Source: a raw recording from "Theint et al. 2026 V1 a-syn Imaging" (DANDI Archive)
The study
The authors inject primary visual cortex (V1) of Thy1-jRGECO1a mice with alpha-synuclein pre-formed fibrils, which seed aggregates like those in Lewy body dementias, or with a control solution, and image the awake mice through a cranial window over the following months.

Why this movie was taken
It is one of many recordings of spontaneous or visually evoked activity, not chosen for what it shows, and may be uneventful. Awake, head-fixed mouse 285, upper layers of V1, 3 months after injection; the file does not say whether fibrils or control were injected. Left: fluorescence of jRGECO1a, a red calcium indicator that brightens in neurons and their processes when they fire; it does not report aggregates. Right: same field, rise above each pixel's 30th percentile in this clip, black 0% to white +72%; the faint flickering grain is photon noise. By protocol, gratings drifting in one of 8 directions were shown to the opposite eye for 1 s, with 3 s of gray between; onsets and directions are not in the file. The clip is an excerpt: 150 frames, 0-59.6 s, each averaging 4 raw frames taken at 10 Hz, so brief events are blurred. Frames were aligned sideways; motion in depth remains and bleaching is uncorrected. Pixels 1.1 µm.

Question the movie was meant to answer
Which neurons or processes, if any, change in calcium signal while gratings are shown, when, and where in the field?

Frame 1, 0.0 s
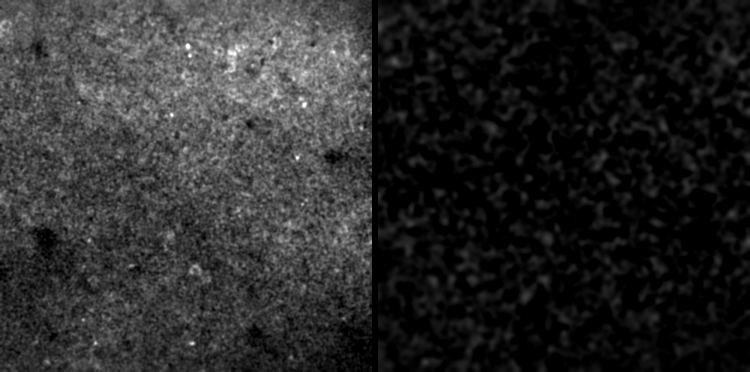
This field is the upper layers of primary visual cortex in an awake mouse, where pyramidal neurons receive visual input through the thalamus and local circuits and many fire preferentially to one direction of motion. When such a neuron spikes, voltage-gated channels admit calcium, which binds jRGECO1a and brightens it. In V1 neurons of Thy1-jRGECO1a mice the signal halves in about 110-180 ms once a visual response ends (PMC6181368), so a brief burst can rise and be largely cleared within one or two of these 0.4 s frames. The gratings test which cells or processes are recruited, and the wider study asks whether seeded alpha-synuclein aggregation changes that activity, although this animal's treatment is not given.

Most of the labelled tissue here is neuropil, the dense felt of dendrites and axons, seen as a diffuse grainy glow with few clear cell bodies; a faint ring in the lower part of the field may be a soma whose nucleus excludes the indicator. The dark gaps are probably blood vessels cut in cross-section. The small bright puncta could be indicator trapped in lysosomes, as described for jRGECO1a elsewhere (PMC4846379), or autofluorescent lipofuscin, so their brightness alone is not activity.

At this moment the network is near its baseline: the change map holds only photon-noise grain, with no soma, dendrite or patch of neuropil standing out. Sparse or weak firing could still be hidden below that noise.

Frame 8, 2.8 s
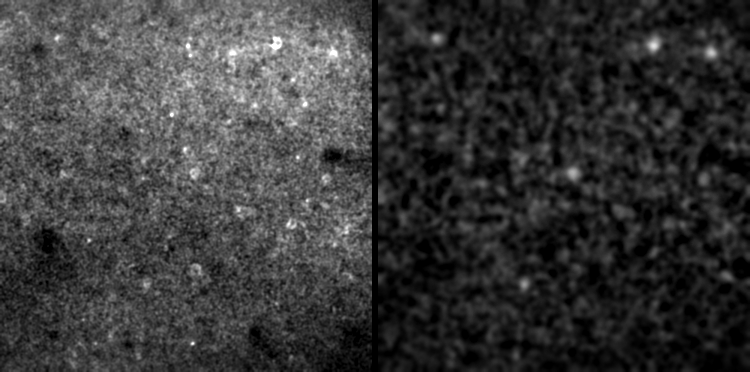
Small, changing sets of neurons are now firing, and they do so in turn rather than together. By 0.8 s a few somata in the centre and left of the field brighten, then fade by 1.6 s, when a different cell beside the faint lower ring is raised. At 2.0-2.4 s a soma right of centre lights up and has largely faded by 2.8 s. A cell near the upper edge builds from 2.0 s and is still bright, joined by others at the upper right, upper left and centre. Several show as rings, the cytoplasm around an indicator-poor nucleus, so cell bodies are more numerous here than I first judged; many were simply dim at rest.

The upper cell's signal over about a second suggests repeated spiking rather than one spike. A grating could drive this, but without onsets spontaneous firing is equally possible. The fainter field-wide rise and fall may be neuropil activity or slight depth motion, which could also bring some somata into view.

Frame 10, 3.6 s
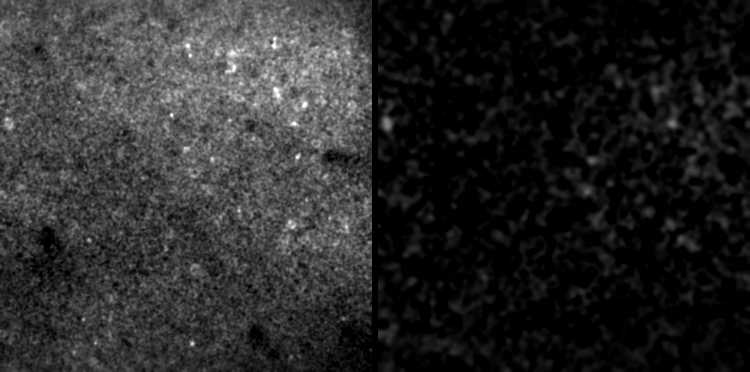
The burst of bright cells is over and calcium is being cleared while the neuropil signal falls by about 7% from its 2.8 s level. The upper cell loses its ring of cytoplasmic signal by 3.2 s while its small puncta stay, which fits a calcium-dependent cytoplasm around puncta that do not report firing. Loss within one 0.4 s frame is what this indicator should do here: with a half-decay of 110-180 ms in Thy1-jRGECO1a V1 neurons (PMC6181368), little signal is left one frame after spiking stops. The usual puncta and vessels keep their places, so the fall does not need the brain to move in depth, although a small shift cannot be excluded.

The central soma fades more gradually and is nearly gone by 3.6 s, so its spiking probably tailed off rather than stopped. A cell at the left edge and one at the upper right brighten at 3.2 s; the left-edge cell stays raised as its surroundings dim, a good candidate for firing that began after the others. These cells light up just after the neuropil peak, as a late or selective response to a grating might, but a single event cannot show that.

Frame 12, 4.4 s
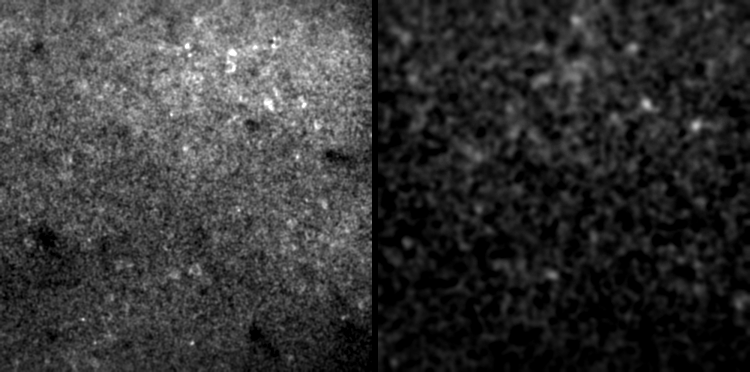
The most convincing neural event in this interval is a brief transient in one small, compact structure, probably a soma, at the upper edge of the field. It brightens abruptly at 4.0 s, then is roughly halved but still raised at 4.4 s. This fast rise and slower fall fit calcium entering with a short burst of spikes and then being cleared.

At 4.4 s the neuropil rises broadly, most clearly across the upper half, and two compact spots, probably somata, brighten at the upper right. Synaptic drive to many dendrites and axons, with a few cells driven to spike, would do this. Some puncta look weaker at the same moment, mainly because the neuropil around them has brightened; they and the vessels stay in place, so there is no clear sign of a new plane.

The left-edge cell is gone by 4.0 s, one frame after it was still bright, which is within this indicator's clearance time, so its signal at 3.2-3.6 s remains a plausible spike burst. No grating response can yet be assigned.

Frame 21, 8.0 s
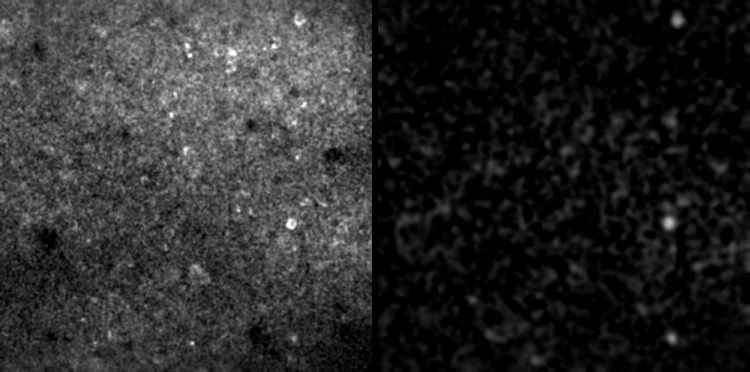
Scattered neurons are firing in short, partly overlapping bouts, on top of a neuropil signal that has stayed raised since 4.4 s. At 4.8 s two left-side somata flare, with weaker signals in a few other cells; at 5.2 s the upper-edge soma that fired at 4.0 s flares again in the same place. All have faded by 5.6 s although the neuropil has not, which favours spiking in these particular cells followed by calcium clearance.

A longer bout starts at 6.4 s in a lower-right group and an upper-right cell. Two central spots build up to 6.8 s and fade as a left-side pair peaks at 7.2 s. A lower-right soma brightens at 6.8 s, peaks at 7.2 s and is still raised at 8.0 s, after the neuropil, which also peaked at 7.2 s, has fallen. Its gradual time course fits sustained firing in this cell. A ring-shaped soma right of centre and another near the upper edge are now bright.

The 7.2 s neuropil peak follows the one at 2.8 s by about the 4 s grating cycle, as an input shared by many cells might, but the 4.8 s flare falls between them, so visual drive remains a guess.

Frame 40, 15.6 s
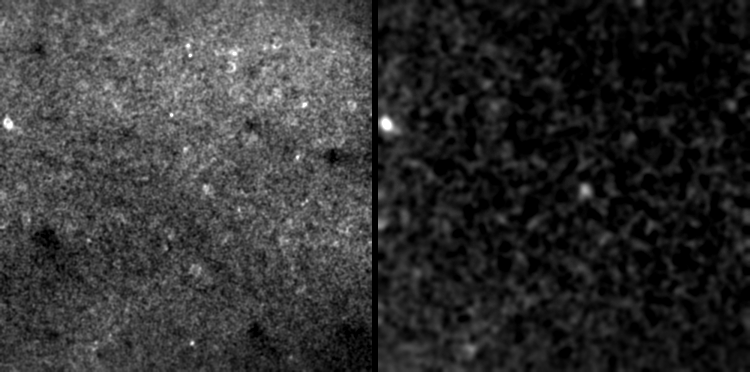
Single neurons keep taking turns to fire, and one of them returns about every 4 s. The ring-shaped soma right of centre is brightest at 8.4 s, while the neuropil sinks to its lowest level so far, stays raised to 9.6 s and is near baseline by 10.4 s; this is sustained spiking in that cell, not a share of a general rise.

A left-side soma is bright at 8.8-9.6 s, undetectable at 10.4 and 12.0 s, then bright again at 13.2 s in exactly the same place. It is the cell that flared at 0.8 and 4.8 s, so it has now fired four times, 4.0-4.4 s apart. That matches the grating cycle and makes stimulus-locked drive likely, though not its phase: it could be answering the grating or the gray screen. At 11.2 s a soma beside the left vessel and a lower-right cell fire together; the lower-right cell is still raised at 12.0 s, when a left-side neighbour joins.

At 14.8 s an upper-central soma flares to the top of the scale for one frame. A left-edge cell, raised earlier at 3.2 s, is then very bright at 15.2-15.6 s, with a central soma moderately so. The neuropil dips at 8.4 and 10.4 s and peaks at 15.2 s, two cycles after its 7.2 s peak, which suggests a shared visual input.

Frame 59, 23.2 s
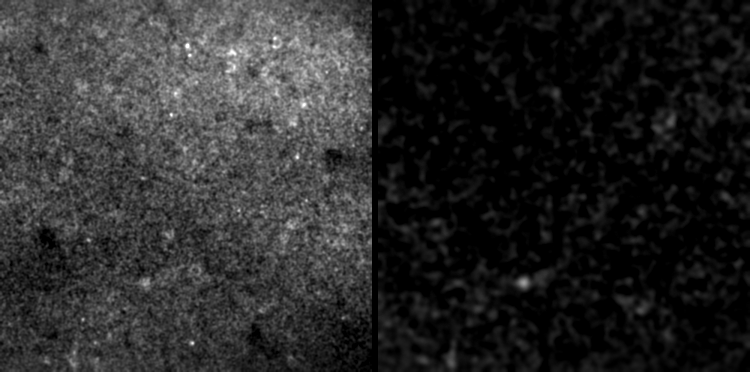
The local network passes through a lull, a bout involving many cells, then sparse firing. By 16.8 s the left-edge and central somata are back to baseline and the neuropil everywhere drops to its lowest level yet while the puncta stay in place, which fits a fall in shared synaptic input.

A central soma flashes at 17.2 s, and the left-side soma that has been returning every 4 s or so flares again at 17.6-18.0 s, saturating the map; two neighbours at the lower right are bright at 18.0 s. All have faded by 18.4 s, when the neuropil dips too. By 19.2 s the neuropil rises across the field with another lower-right cell and many weaker somata, then is low again by 20.0 s.

The strongest single event of the quiet stretch comes at 22.4 s, when the upper-central soma that flared at 14.8 s saturates the map again in the same place and is nearly clear one frame later: a second short, strong burst. By 23.2 s the clearest signal is one soma to the side of the lower ring.

The largest neuropil peaks so far, at 2.8, 7.2, 15.2 and 19.2 s, fall within 0.4 s of the same phase of a 4 s cycle; smaller rises fall elsewhere. Gratings are therefore probably driving part of the neuropil signal, with other activity superimposed.

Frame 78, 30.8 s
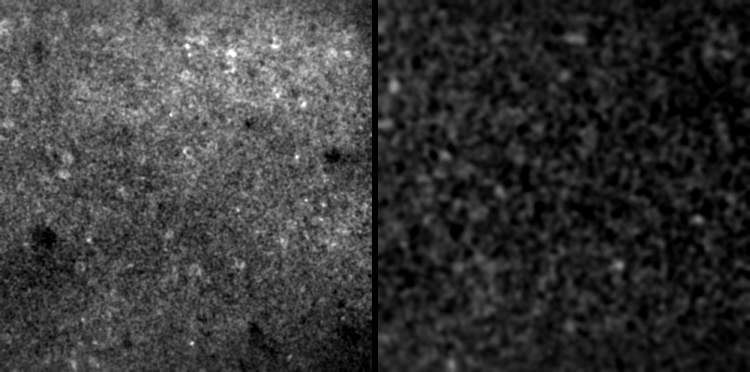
Small sets of neurons fire in two separate bouts, and then the neuropil dips and rises. The soma beside the lower ring peaks at 24.0 s. A left-side soma fires at 24.0-24.8 s, with weaker signals in its neighbour, a central cell and an upper-right cell, against quiet neuropil. By 25.6 s mainly the upper-right cell remains, joined by a neighbour. At 27.2 s the left pair is raised again in the same places, alongside a bright ring-shaped soma beside the left vessel and several other cells. This fits repeated spiking. The ring-shaped soma and a lower-right cell that is now weakly raised also fired together at 11.2 s, exactly four grating cycles earlier, so a shared visual preference is possible.

All of these have cleared by 28.4 s, when the neuropil also drops. It then rises diffusely by 29.6 s and again by 30.8 s, with only weak somata, as a shared synaptic input below spike threshold in most cells would do. An upper-right vessel gap looks elongated at 23.2 and 28.4 s yet compact at 25.6 and 30.8 s, but the puncta around it keep their places and brightness, so this is more likely noise or passing blood than a change of plane; slight depth motion cannot be excluded.

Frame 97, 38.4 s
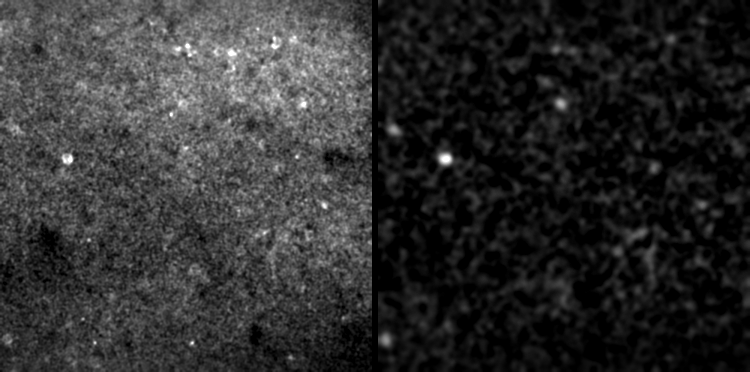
Cells that fired together early in the recording now fire together again, 32 s later. The neuropil peaks at 31.2 s with the left-edge cell and a few left-side somata raised, then weak, scattered somata follow. At 34.4 s an upper-right soma flares beyond the top of the map's scale, then is near baseline by 36.0 s, probably a strong spike burst followed by clearance.

At 35.2-35.6 s the neuropil peaks again and the left-edge cell and a central soma saturate the map, with an upper-right cell raised. All three were raised at 3.2-3.6 s. Thirty-two seconds is eight 4 s cycles, the time needed to show all eight directions once, so these cells are probably answering the same grating direction in a sequence of fixed order. The left-edge cell also fired at 15.2 and 31.2 s, at the same phase of the cycle, so it is not restricted to one direction.

The left-side soma behaves differently: it flares at 36.0-36.4 s, dims by 37.2 s and peaks again at 38.0-38.4 s. Two separate bursts fit better than depth motion, and their 1.6 s spacing means one of them at least is not grating-locked. A cell near the upper edge fires at 36.0 s. A faint branching process at the lower right at 38.4 s may be a dendrite, either active or newly in focus.

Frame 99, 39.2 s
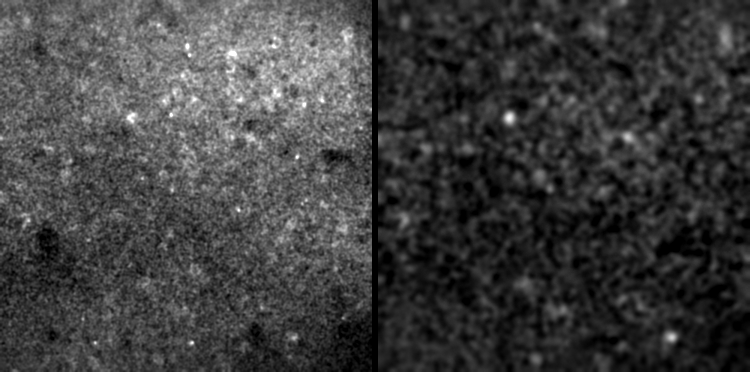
The active set turns over within 0.8 s, as one cell's calcium clears and another group begins to respond. The left-side soma falls from one of the brightest cells at 38.4 s to a faint trace at 38.8 s, losing about 60% of its signal in one frame and the rest in the next. That is ordinary clearance for this indicator, so its two peaks stand as separate bursts.

A lower-right soma rises in place from 38.8 to 39.2 s. It is the cell that rose at 6.8 s and peaked at 7.2 s, and it has been silent since: it answers again exactly eight grating cycles later, which is the best evidence yet that one particular grating drives it. An angular soma beside the upper-right vessel gap, perhaps with a thin dendrite at 38.8 s, also stays raised. A soma left of centre flares at 39.2 s; it too was weakly raised around 7.2 s.

The neuropil rises broadly to a peak at 39.2 s, one cycle after its 35.2 s peak, so shared visual drive is probable. The dark, round probable nuclei now showing among the upper-right cells stand out because the tissue around them has brightened, so they need not mean a new plane.

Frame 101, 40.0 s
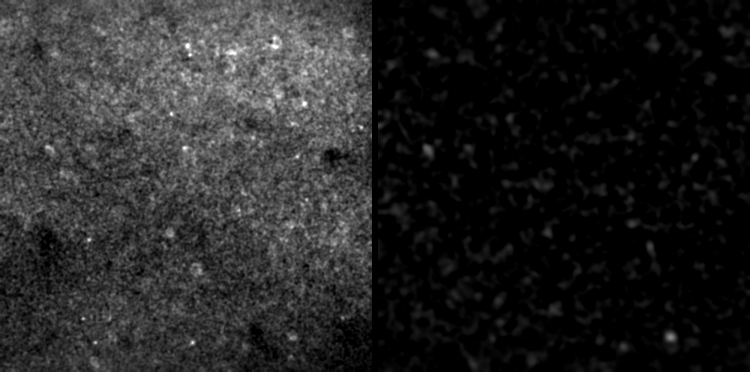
A group of neurons answers together and then falls silent together. At 39.6 s a left-side soma flares to the top of the scale, with a weaker cell at the upper left, several upper-right cells and an elongated structure near the centre; the lower-right soma reaches its peak, while the soma left of centre is already fading. Many of these were active around 7.2 s as well: about a dozen cells are raised in both bouts, where chance overlap would give about three. The same grating direction, returning after eight cycles, probably drives them.

By 40.0 s most of this is gone and the neuropil has fallen by about 10% across the field, as it did after its peaks at 7.2 and 19.2 s. Shared input ending with the stimulus, followed by rapid calcium clearance, explains this without a change of plane: the main puncta and vessels are unmoved, and the upper-right cells dim along with the neuropil around them. The lower-right soma is dimmer but still clear and the left-side soma keeps a trace, so cells whose firing lasted longest retain the most calcium.

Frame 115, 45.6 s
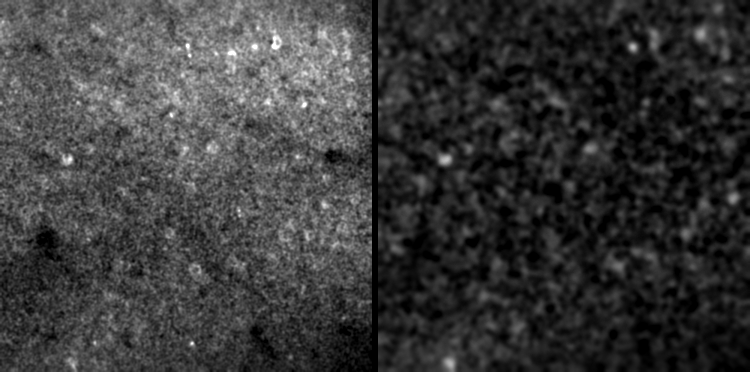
Two kinds of firing alternate here: bouts that do not keep to the grating responses' phase, and a response that repeats an earlier one. At 41.6-42.0 s the left-side soma saturates the map, with a left-edge cell, a pair near the upper edge, a right-edge cell and two lower-right cells raised by 42.0 s. The neuropil stays quiet, so spiking in these particular cells fits. By 42.8 s the signals have largely cleared, leaving one lower-right soma faintly visible.

At 43.2-43.6 s a different set fires: the soma beside the left vessel, a lower-right cell and an upper-left cell, with an upper-right soma. The first three also fired at 11.2-11.6 s, exactly 32 s and eight gratings earlier, so they are probably answering the same direction again. By 44.4 s they have faded, and a cell above centre is raised at 44.8 s.

The left-side soma flares again to saturation at 45.2 s and is fading by 45.6 s. Its last bouts, at 38.0, 41.6-42.0 and 45.2 s, are 3.6-4.0 s apart, but come 1.2-2 s before or after the times when other cells repeat, so it probably fires during the gray screen, spontaneously or as a rebound. At 45.6 s the neuropil rises broadly, also off the grating responses' phase.

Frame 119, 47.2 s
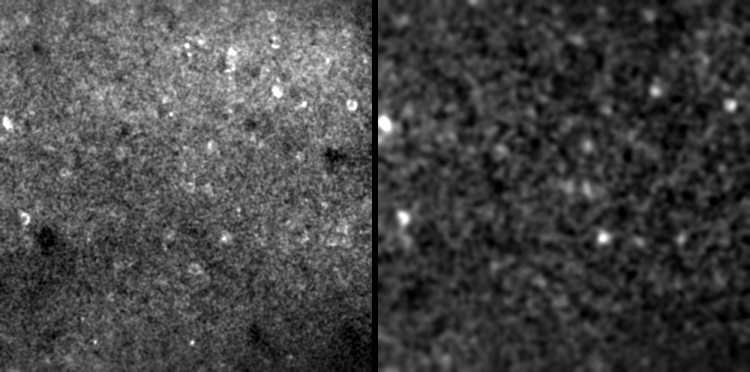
Neurons fire in rapid succession, and by 47.2 s a scattered group becomes active together as the neuropil surges. A right-side soma is raised at 46.0 and 46.4 s and still faint in place at 46.8 s, as expected for calcium clearance after spiking. A central soma, moderately raised at 46.4 s, flares to the top of the scale at 46.8 s, then drops by more than half in one frame, a normal fall for this indicator after a strong burst.

A soma beside the left vessel shows a cytoplasmic crescent at 46.8 s that strengthens in place at 47.2 s. A left-edge cell, two upper-right cells and one below centre join it as the neuropil rises by about 8% in that single frame. The left-edge cell and, more weakly, the crescent soma and the far-right cell were also raised at about 15.2 s, 32 s earlier, and the neuropil peaked then too. The same grating direction is therefore probably driving them again, with shared input reaching the neuropil everywhere. The bright upper-right ring dims at the same time, but the puncta and vessels hold their places, so its own firing has more likely ended than the plane changed.

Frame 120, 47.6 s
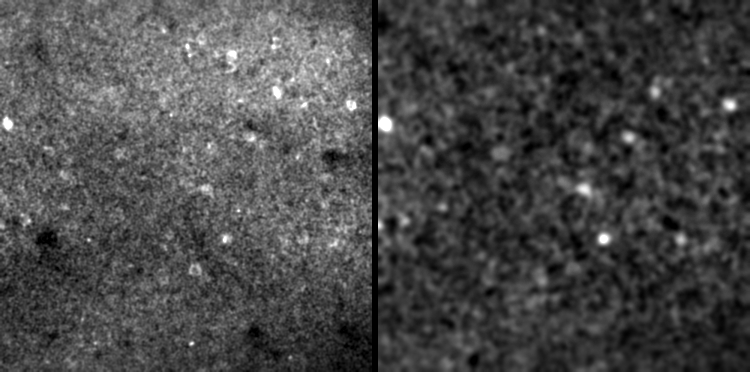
A small group of neurons keeps its calcium raised while the neuropil reaches its highest level of the recording so far, about 12% above its usual value. The left-edge cell, the soma below centre and the two upper-right cells are all still bright in the same places, the left-edge cell and the far-right one somewhat more so. With a half-decay below 0.2 s in this line (PMC6181368), holding or building over two frames means that these cells are still spiking, not just clearing calcium.

Two somata join: one beside the upper-right vessel gap, and a central one where only a faint patch stood at 47.2 s. The central cell was also moderately bright at 15.6 s, beside the very bright left-edge cell, exactly 32 s ago. Two cells repeating the same order of onset at the same point in the eight-direction sequence is hard to explain except by the grating.

The crescent-shaped soma beside the left vessel has largely faded, as it would if its spiking ended first. The small vessel gap changes outline again, but the fine structure of the tissue matches the previous frame better than usual, so the response is not a product of motion.

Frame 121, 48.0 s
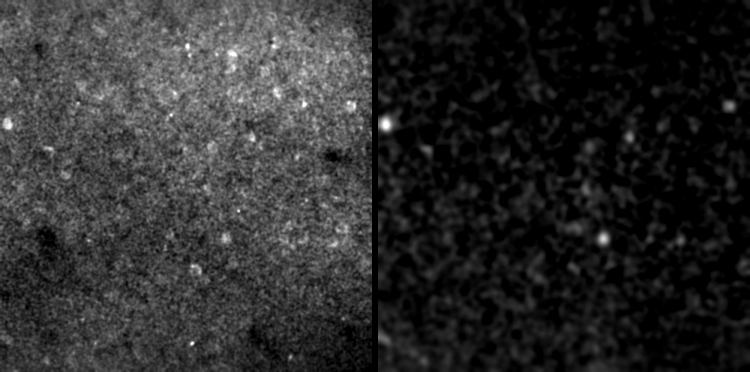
The co-active group is winding down, but cell by cell rather than all together. Relative to its surroundings the left-edge cell is only slightly dimmer, the soma below centre and the one beside the upper-right vessel gap have lost about a fifth to a quarter, and the far-right cell about 40%, all in the same places. Unequal declines like these fit calcium being pumped out after bursts that ended at different times, with the left-edge cell possibly still spiking.

The neuropil falls by about 12% across the whole field in the same 0.4 s. Such a fall has followed most of its on-phase peaks, and it fits synaptic drive ending with the grating while calcium clears quickly from thin processes. The tissue's fine structure does not change with it, so depth motion is not needed. The central soma drops to about half and the other upper-right cell has almost gone, both within what clearance alone allows.

Of the four cells that were bright at 47.2 s and stayed so, three are left. No new cell flares clearly.

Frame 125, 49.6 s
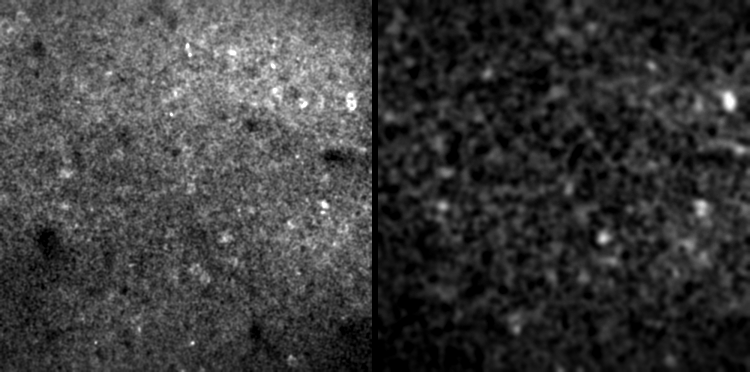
The neurons go nearly quiet and then a partly familiar set fires again. By 48.4 s the left-edge cell, the soma below centre and the far-right cell are down to weak signals, and by 48.8 s the neuropil too sits near its lowest. Falling by more than half in 0.4 s is normal for jRGECO1a in this line, and the lower ring stays in view, so this reads as spiking ending and calcium clearing.

The neuropil then rises broadly from 49.2 s, when one upper-right soma brightens. At 49.6 s the far-right cell flares, the soma below centre returns in place, and a cell below the right-hand vessel joins them. This comes only 2.0 s after the previous neuropil peak and has no counterpart 32 s earlier, so it is probably not a response to the next grating; spontaneous network activity or arousal is more likely. A thin bright line appears along the vessel's edge for this one frame and could be an active process or a slight shift of the tissue.

The persistence of the left-edge and central cells at 47.2-48.0 s remains best explained by spiking and clearance.

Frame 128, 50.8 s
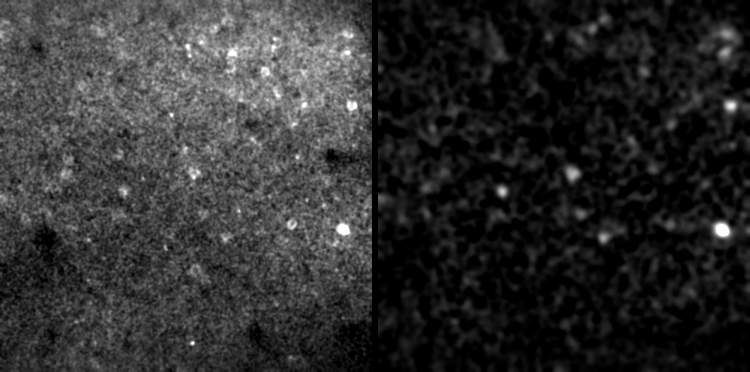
One lower-right soma fires a strong spike burst while several others turn over around it. This cell is not visible at 50.0 s, saturates the change map by 50.4 s and is still as bright in place at 50.8 s. The neuropil has fallen from its 49.6 s level and does not rise with it, so calcium held up by repeated spiking in this cell fits well. It was not bright 32 s earlier, so nothing links it to a particular grating direction.

A soma beside the lower ring flares at 50.0 s and is gone by 50.4 s. It is the cell that flashed at 1.6 s, and a one-frame flash is what a short burst should look like with this fast-decaying indicator. The soma below centre dims, recovers and weakens again in place, and the far-right cell dims by about 40% and then returns brighter than before at 50.8 s, so both have probably fired more than once since 49.6 s.

Somata at the centre, left of centre and upper right join at 50.8 s. Together these look like ongoing activity between grating responses rather than one shared response.

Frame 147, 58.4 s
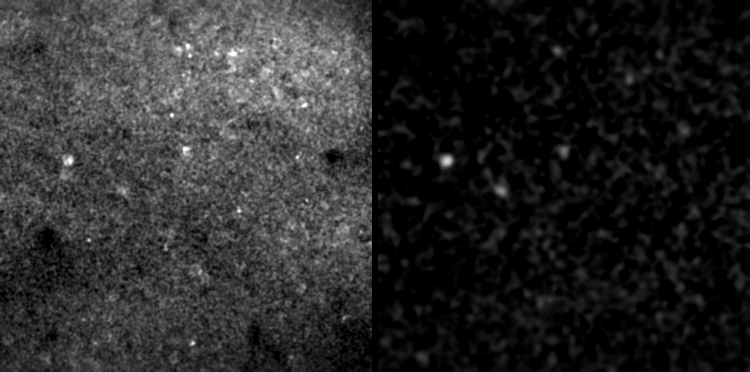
Calcium clears from the strongly firing lower-right soma, and other neurons then take brief turns against a falling and rising neuropil. That soma is about halved at 51.2 s, weakly raised in the same place at 52.0 s and at baseline by 53.2 s, which supports a strong spike burst. The neuropil is very low at 51.6 s, jumps up at 52.4 s, is low again at 53.2-53.6 s and is raised from 54.4 to 56.0 s.

The left-side soma fires three more bouts, at 52.4-52.8, 54.0 and 58.0-58.4 s, saturating the map in the last two, which are 4.0 s apart. These lie off the phase at which other cells repeat, so it probably fires mainly during the gray screen. A soma near the upper edge, weakly raised at 52.0 s, flares at 54.4 s.

From 55.2 to 56.4 s a scattered set is active, from beside the upper-right vessel gap to the lower-left corner. The soma to the side of the lower ring fires throughout it and, like a left-side cell at 56.0 s, had also fired at 23.2-24.4 s, 32 s before: probably the same grating direction returning. All have faded by 57.2 s, when the cell touching the lower ring is weakly raised again. By 58.4 s the soma left of centre seen at 50.8 s is raised too.

